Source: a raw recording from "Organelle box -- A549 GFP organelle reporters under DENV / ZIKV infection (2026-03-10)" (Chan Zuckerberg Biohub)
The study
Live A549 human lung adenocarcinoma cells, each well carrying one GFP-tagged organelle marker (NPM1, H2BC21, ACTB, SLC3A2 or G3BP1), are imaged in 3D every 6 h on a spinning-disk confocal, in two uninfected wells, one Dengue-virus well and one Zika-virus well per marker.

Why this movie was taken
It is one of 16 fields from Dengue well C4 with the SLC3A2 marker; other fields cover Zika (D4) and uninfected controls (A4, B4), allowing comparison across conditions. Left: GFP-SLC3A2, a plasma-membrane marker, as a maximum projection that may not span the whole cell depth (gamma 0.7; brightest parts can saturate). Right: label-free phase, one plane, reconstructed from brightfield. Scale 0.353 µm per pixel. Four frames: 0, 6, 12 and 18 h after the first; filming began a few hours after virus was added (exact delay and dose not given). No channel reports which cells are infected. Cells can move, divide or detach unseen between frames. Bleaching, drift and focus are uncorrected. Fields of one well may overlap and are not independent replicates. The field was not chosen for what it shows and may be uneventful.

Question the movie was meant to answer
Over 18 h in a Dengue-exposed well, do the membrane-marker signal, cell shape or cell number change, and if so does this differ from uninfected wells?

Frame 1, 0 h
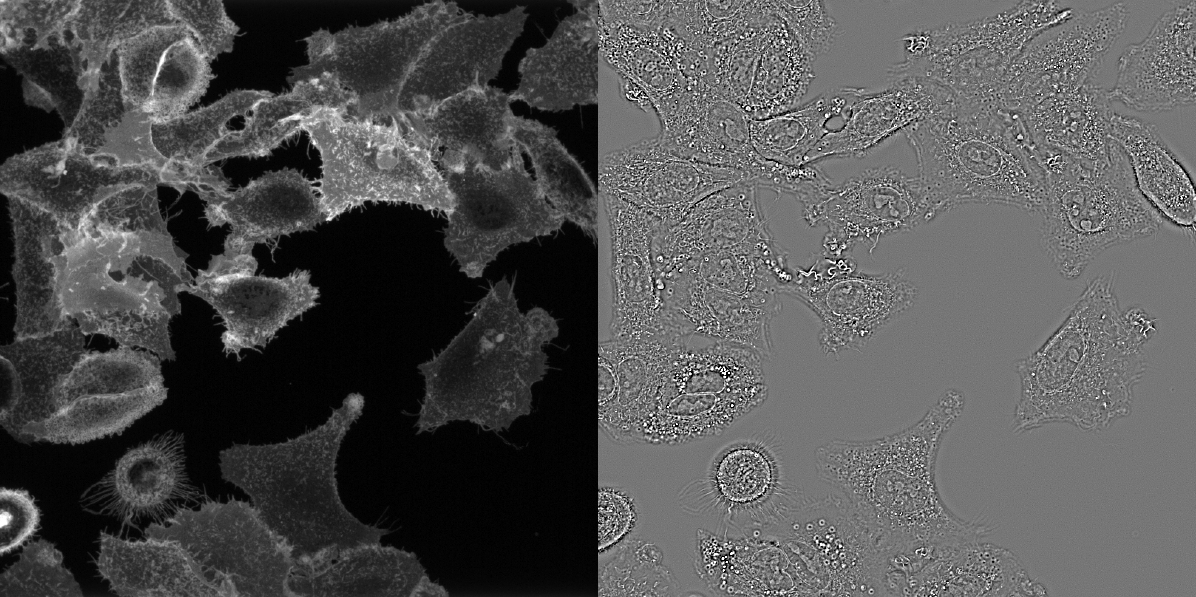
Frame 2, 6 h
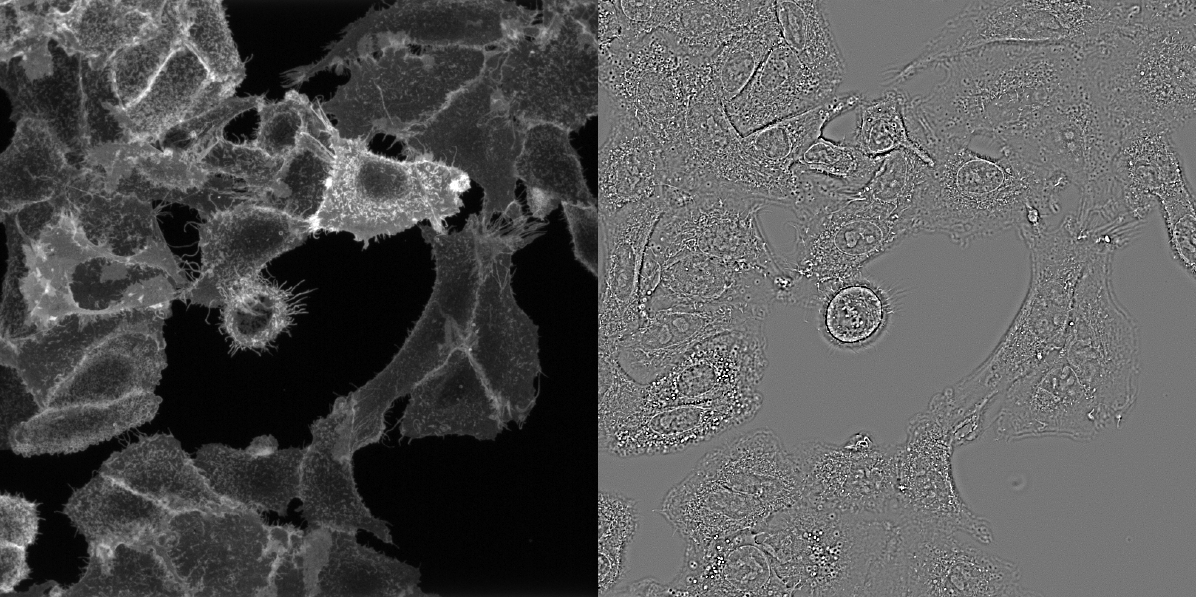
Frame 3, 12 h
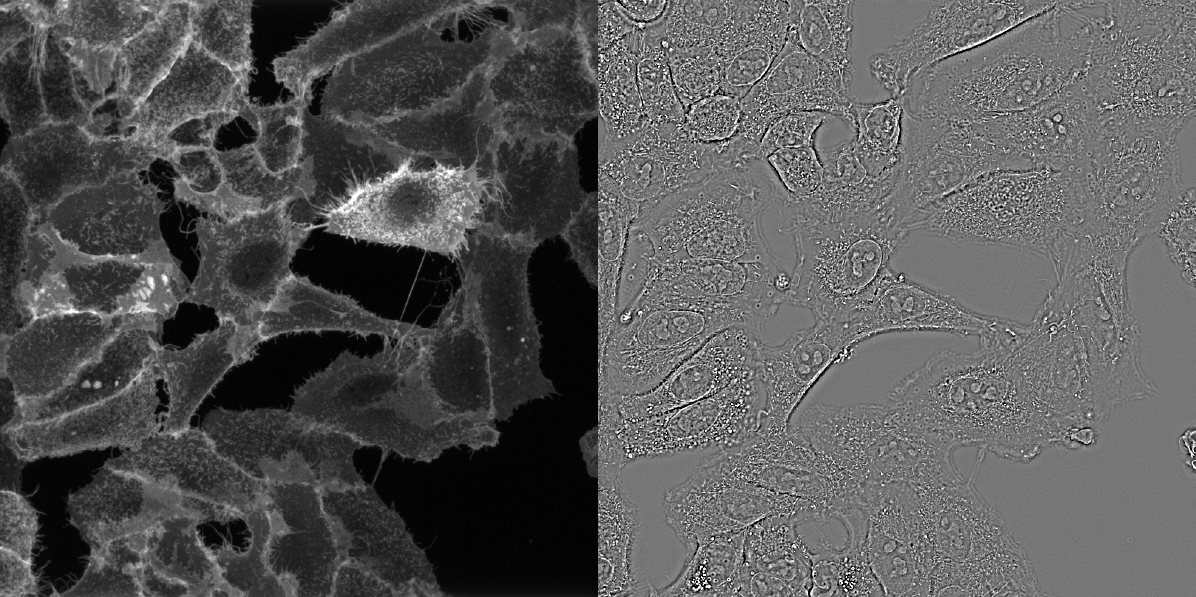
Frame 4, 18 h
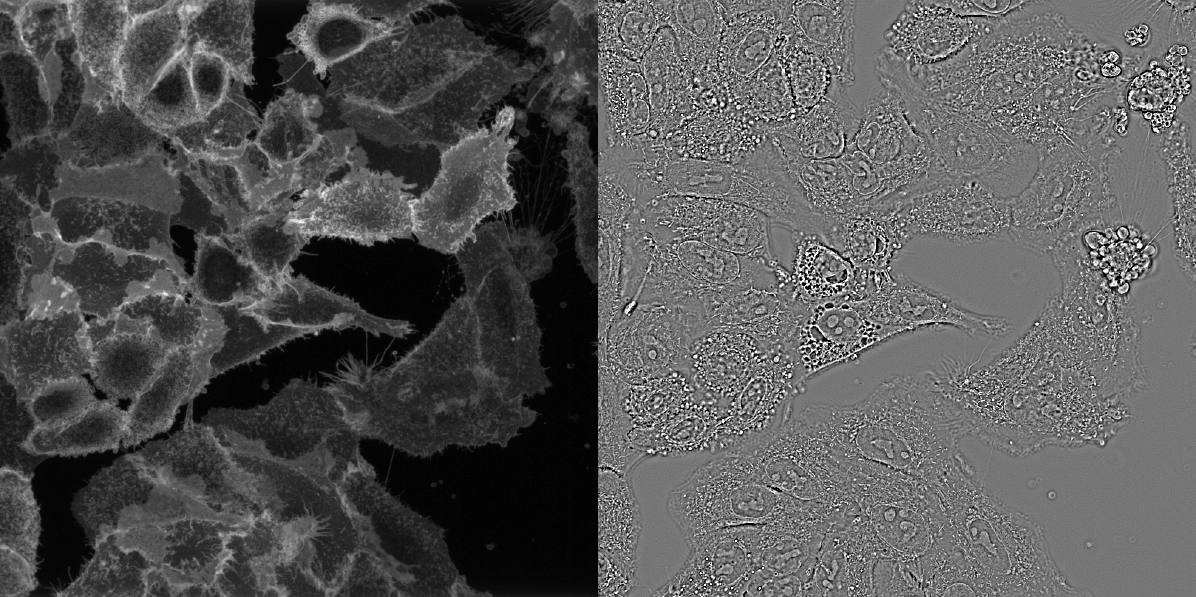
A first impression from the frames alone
Large vacuoles appear together in adjoining central cells, with no obvious SLC3A2 on their rims. Frames: both cells are packed with large phase-visible vacuoles at 18 h. Cells in the same place looked ordinary at 12 h, with clear nuclei. The marker channel shows dark cell centres and no evident bright rings matching the vacuoles. Inference: fresh macropinosomes carrying much plasma membrane would be expected to show SLC3A2 rims, so dilated ER or matured, marker-poor endosomes fit better. The thin or incomplete projection could hide faint rims. Established: the related Zika virus can swell ER into vacuoles in other cells (PMC6971992). The notes report vacuolated cells at 18 h in two other fields of this dengue well and none in three uninfected fields, but those controls are sparser and all dengue fields share one well. Adjacency could reflect local viral spread, shared lineage or a shared local stress.

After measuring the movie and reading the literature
Fluid-filled bubbles appear in a few virus-exposed cells
Between 12 and 18 hours of filming, two neighbouring cells in a dengue-exposed well filled with micrometre-sized, fluid-like bubbles without a clear surface-membrane rim; three similar cells turned up in one other dengue field and one Zika field and none in three sparser uninfected fields, too few to show that the virus is the cause.

The vacuoles are real; their link to dengue is not established. Tests for viral antigen, ER, lysosome or lipid cannot be run on these files. The one density control that could be run does not discriminate: among well-covered 18 h tiles, vacuolated cells lie in 3 of 62 virus-exposed and 0 of 35 uninfected tiles.

Two adjoining cells in the main field are packed with dark-lumen, bright-walled compartments at 18 h, about 25 and 15 segmented, median about 2 µm. Cells in the same place looked ordinary at 12 h. A third neighbour is mildly affected. Focus, registration and saturation do not explain it, and neighbours in the same phase plane look normal. The phase panel is one reconstructed plane, so lumen sign and size are plane-dependent. Dark lumens with thin shared walls suggest dilute fluid rather than lipid.

SLC3A2 contrast at the walls is within the null in both main cells; an injected rim of 10% of local signal would have shown in the lower cell, about 30% in the upper. In DENV_8 the whole-cell value is slightly above null, against the no-rim reading, but the septa alone are within it. The GFP projection may not reach the vacuole plane and includes an overlapping bright lamella, so it could itself hide rims. Missing rims argue against fresh macropinosomes but do not choose between ER and matured endolysosomes.

By eye, 5 clear vacuolated cells occur in 3 of 3 virus-exposed fields (two, two and one, the last in Zika) and none in 3 uninfected fields. Controls are sparser, each virus has one well, scoring was unblinded and automatic screens failed. Two of the five cells lie in less-covered tiles, so dense crowding is not required.

The best reading is late virus-linked vacuolation, most simply ER swelling (about 40%); virus-independent stress (about 30%) and endolysosomal swelling (about 25%) remain. Adjacency is uninformative: the supposed bridging sister is not vacuolated, and cells cannot be followed across 6 h.

The record does not mention vacuoles. The nearest paper opened, PMC6971992, reviews ER-derived vacuoles in Zika-infected cells; dengue coculture vacuolates monocytes (PMC8121593). The primary Zika paper was not open. What is left as new is the setting: live dengue-exposed A549 cells beside a surface-membrane marker. Dengue antigen, ER-lumen and LAMP1 staining with blind, density-matched scoring would decide it.

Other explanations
(1) Virus-independent stress, crowding or dying-cell vacuolation: about 30%. For: virus fields are denser (18 h coverage 0.78-0.87 against 0.55-0.72), blebbing cells lie in the same main frame, matched tiles do not discriminate. Against: none seen in 35 well-covered uninfected tiles; 2 of 5 cells in less-covered tiles.
(2) Swollen endolysosomes or matured, marker-poor macropinosomes in virus-exposed cells: about 25%. For: rounded, variably sized, fluid-like compartments; surface protein can be lost on maturation. Nothing measured speaks against it; needs LAMP1 or dextran.
(3) Lipid droplets: about 3%. Droplet-like granules elsewhere are small and bright or ringed; these lumens are dark with thin shared walls, polygonal when packed. Phase sign depends on focus, so not absolute.
(4) Reconstruction or focus artefact: about 2%. Neighbours in the same plane look normal, focus unchanged.
Fresh macropinosomes with full surface SLC3A2 are disfavoured in the main cells by the injected-rim test, but not excluded, since the projection may miss the vacuole plane.
Adjacency: spread, lineage and local stress cannot be separated. The supposed bridging sister beside the lower cell is not vacuolated.

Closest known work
Nearest opened: PMC6971992 (passages), a review citing Monel et al. 2017 for extensive ER-derived vacuoles and paraptosis-like death in Zika-infected cells. Same: cytoplasm packed with vacuoles. Different: Zika, EM and known infection. PMC7508361 (passages): Zika-infected human myoblasts, strong vacuolation by EM at 48 h. PMC8121593 (passages): dengue coculture vacuolates blood monocytes, 82.5% against 24.1% mock at 24 h, linked to TNF-alpha; same virus, immune cells, no virion release. PMC9640912 (keywords only): live ER reporter in dengue infection; no match for vacuol, dilat, swell or A549. PMC5470047 (Monel et al. 2017): not open, so whether it tested dengue or A549 is unchecked. PMC7697661 and PMC9555206 (abstracts): vacuoles in Zika-infected neural progenitors. PMC11721386 and PMC10754076 (abstracts): ER remodelling by flaviviruses. Left as new: live vacuolated A549 cells in a dengue-exposed well beside a surface-membrane marker, with no clear rim; a setting, not a mechanism.

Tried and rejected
Automatic screens were not specific or not sensitive, so no automatic rate is claimed. The first rim test returned no values through a mask error and was replaced. The cell-level Fisher test in a check used guessed cell totals and is discarded; field-level 3/3 against 0/3 gives p = 0.10, and fields are not independent. A density-matched tile count was then run and does not discriminate. Small dark-centred granules in uninfected2_3 were checked: scattered and visibly smaller, without large packed lumens. A single larger round vacuole in ZIKV_9 at 12 h was noted but not counted as a vacuolated cell. The "rapid" and "clustering" parts of the earlier novel case were dropped: one 6 h gap and one adjoining pair do not support them.

